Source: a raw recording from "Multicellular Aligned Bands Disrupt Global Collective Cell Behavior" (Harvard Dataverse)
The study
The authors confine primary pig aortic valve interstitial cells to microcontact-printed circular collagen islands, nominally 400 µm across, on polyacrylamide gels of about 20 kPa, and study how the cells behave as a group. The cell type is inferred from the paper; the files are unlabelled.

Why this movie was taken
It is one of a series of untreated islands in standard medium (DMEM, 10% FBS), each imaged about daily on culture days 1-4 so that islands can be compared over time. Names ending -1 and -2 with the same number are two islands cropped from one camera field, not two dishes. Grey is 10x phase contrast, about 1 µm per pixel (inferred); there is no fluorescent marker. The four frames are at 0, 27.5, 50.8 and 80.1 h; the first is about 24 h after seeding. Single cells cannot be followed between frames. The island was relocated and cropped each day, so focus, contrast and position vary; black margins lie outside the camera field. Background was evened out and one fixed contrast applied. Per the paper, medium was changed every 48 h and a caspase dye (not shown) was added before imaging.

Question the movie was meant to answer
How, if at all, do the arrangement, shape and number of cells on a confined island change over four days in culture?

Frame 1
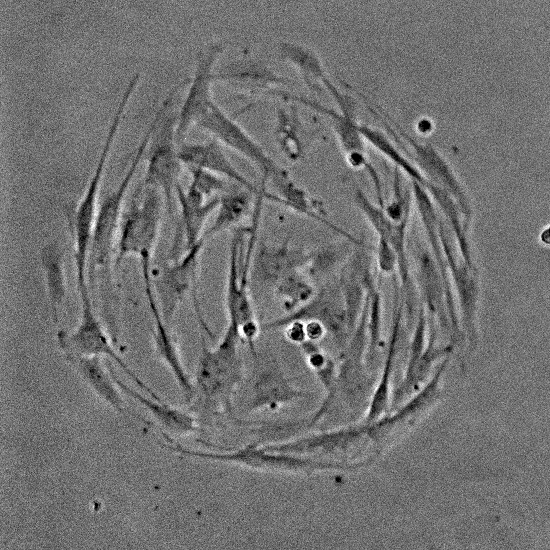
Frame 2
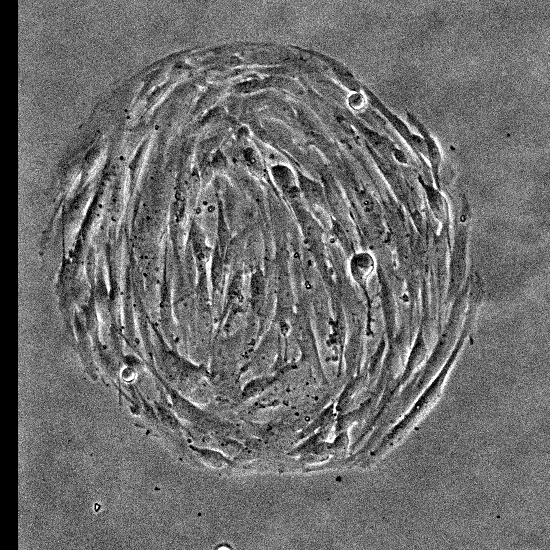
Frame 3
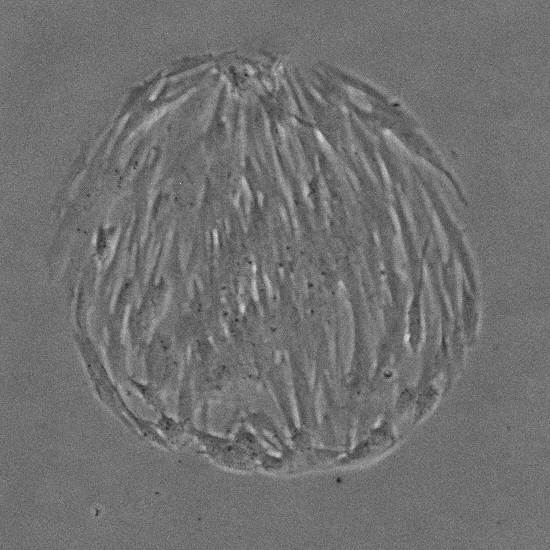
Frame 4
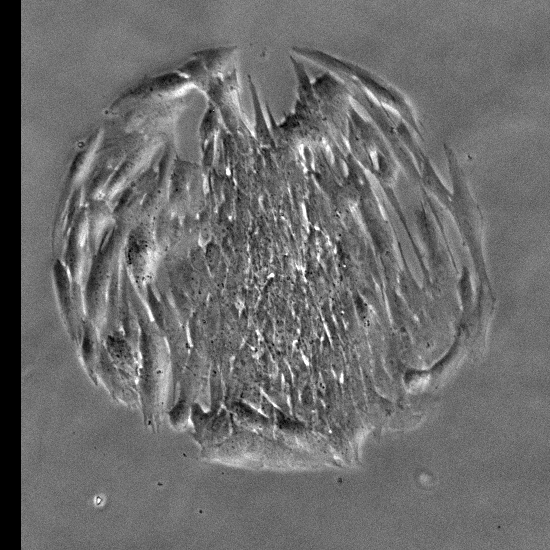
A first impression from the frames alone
The rim segment that opens at 80 h nearly coincides with one that had no cells across it at 0 h. Seen: at 0 h two spindle cells end at this rim with a bare stretch of roughly 50 µm between their tips, while the opposite rim already carries an overlapping band. The stretch is covered by arches at 27 h, becomes the convergence point at 53 h with a small break beside it, and holds the notch at 80 h. Gel debris sits at nearly the same crop coordinates on all days, so the positions are roughly comparable. Inference: this pole may be a pre-existing weak spot, from a local printing defect or from late coverage with little deposited matrix, and not simply the place of highest tension. The notes explain the failure by contraction alone; this adds a substrate or history explanation. It is one site, and 0 h has other gaps, so chance is possible.

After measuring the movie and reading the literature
Early bare rim does not predict later tear
On one island of heart-valve cells the edge tore on day 4 where few cells lay on day 1, but across four islands only 1 to 4 of 13 sparse edge stretches tore, about what chance would give, so this match does not show a weak spot.

First, what could not be tested: collagen and matrix were not imaged, no forces were seen, and the source paper could not be opened. The test that could be run, whether early bare rim predicts later gaps, came out negative but has little power.

The first reader's sequence is real. At 0 h two spindle tips end about 60 px apart at 87-101 degrees; at 80 h a notch spans about 85-99 degrees. In between the segment is covered (27 h) and then crowded (53 h), with a shallow break beside it at 79-84 degrees. Debris supports alignment to a few pixels on the first three visits; at 80 h the offset was read by eye.

The inference is not supported. At 0 h, 9-19% of equal windows were as empty, and the emptiest stretch, 46-60 degrees, became dense instead of opening. The 53 h break sits on rim that carried cells at 0 h. Over four islands, 1-2 of 13 bare sectors meet a gap at 53 h and 2-4 of 13 in the last attached frame; overlap is 6 of 216 gap degrees against 17.9 expected (p 0.85), and 19 of 183 against 16.0 (p 0.34). Hand-set arcs gave p 0.66. Three other islands opened at rim that was well covered at 0 h. 

Some evidence points the other way. Island 13-2's 80 h gap did track early bareness (p 0.03-0.06), one pole of 29-2 was thinly covered before it opened, and in the main island the bare pole opened while the covered one held. The automatic test also missed the main notch itself, so it could miss others, and frames of two islands could not be registered.

Alignment is a possible common cause: in this island the axis was within about 6 degrees of final at 0 h, and the notch is 7 degrees from its pole. But hand-set arcs put only 6 of 9 gaps within 25 degrees of a pole (p 0.027), and automatic gaps weaken this to p 0.07-0.33. It remains suggestive.

Background flattening, focus changes and thin flat cells can alter what counts as bare, but the two main gaps are visible directly, so processing did not create them. 

Retraction of tensed 400 um islands on soft collagen-printed gels is known (PMC8514103), and so are adhesive cell footprints (PMC8257581). What is left is one coincidence in one island. Labelled collagen and blinded rim scoring across all untreated islands would settle it.

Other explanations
(1) Persistent printing defect, about 8%. For: near-exact match. Against: the segment was covered at 27 h and crowded at 53 h. The needed test, labelled collagen, cannot be run. 
(2) Late coverage leaves little matrix, about 12%. For: cell footprints aid adhesion elsewhere (PMC8257581); island 13-2's 80 h gap tracked early bareness (AUC 0.88-0.91, p 0.03-0.06) and 2 of its 3 bare sectors meet a gap by then; in main the bare pole opened while the covered one held. Against: p 0.34-0.85 pooled; 28-2 (149-166, 281-293 deg), 13-2 (308-316) and 29-2 (294-312) opened where texture at 0 h was 3.9-4.9; main's first break is on covered rim. 
(3) Common cause through the axis: part of the best explanation, suggestive only. 
(4) Medium change or handling tearing an edge, about 10%: untestable with daily frames. 
(5) Artefact of cropping, focus or background flattening, about 5%: the 0 h and 80 h gaps are visible directly, but thin flat cells can look empty, and a few px of misregistration shift the angles slightly.

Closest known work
Nearest opened: PMC8514103 (excerpts). Same: 400 um collagen circles on 12 kPa gels; tractions concentrate at the rim, islands lose circularity and retract, likened to active dewetting. Differs: RAS-transformed epithelium; no test of early rim coverage in the excerpts. Left as new: only the coincidence in one valve-cell island. 
PMC13469578 (excerpts): model, citing MDCK work on soft gels, of holes triggered near topological defects; differs: simulation, not a rim notch of spindle cells. 
PMC8257581 (excerpts): cells leave fibronectin/laminin footprints that aid later adhesion and migration; differs: MDCK, no sheet tearing. 
PMC10019763 (excerpts): myoblasts converge at +1/2 defects in an ECM-dependent way; differs: bilayering, no rupture in the excerpts. 
PMC10778193 (header and abstract opening only): same group, valve-cell spheroids. 
PMC10334361: source paper, could not be opened.

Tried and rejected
Rim-inset AUC at three thresholds: unstable, with 0, 10 or 26 deg of gap in main; given little weight. It favoured bareness in 13-2 at 80 h (0.88-0.91) and, weakly, 28-2 at 80 h (0.72-0.77, p 0.11-0.20), not elsewhere. The hand-set arcs of a check were not blinded and mixed days; replaced as main test by automatic gaps with joint rotation, which weakened the axis result. A check also counted first-gap frames only, and its main entry used the 80 h notch and left out the shallow 53 h break. My earlier statement that 29-2 was covered all round both poles was too strong: its 94-112 deg pole looks covered by thin flat cells, but its texture was only 2.4 and 103-109 deg falls under the bare cut. Registration was not found for 28-2 and 29-2 (correlation 0.06-0.16; zero shift assumed).

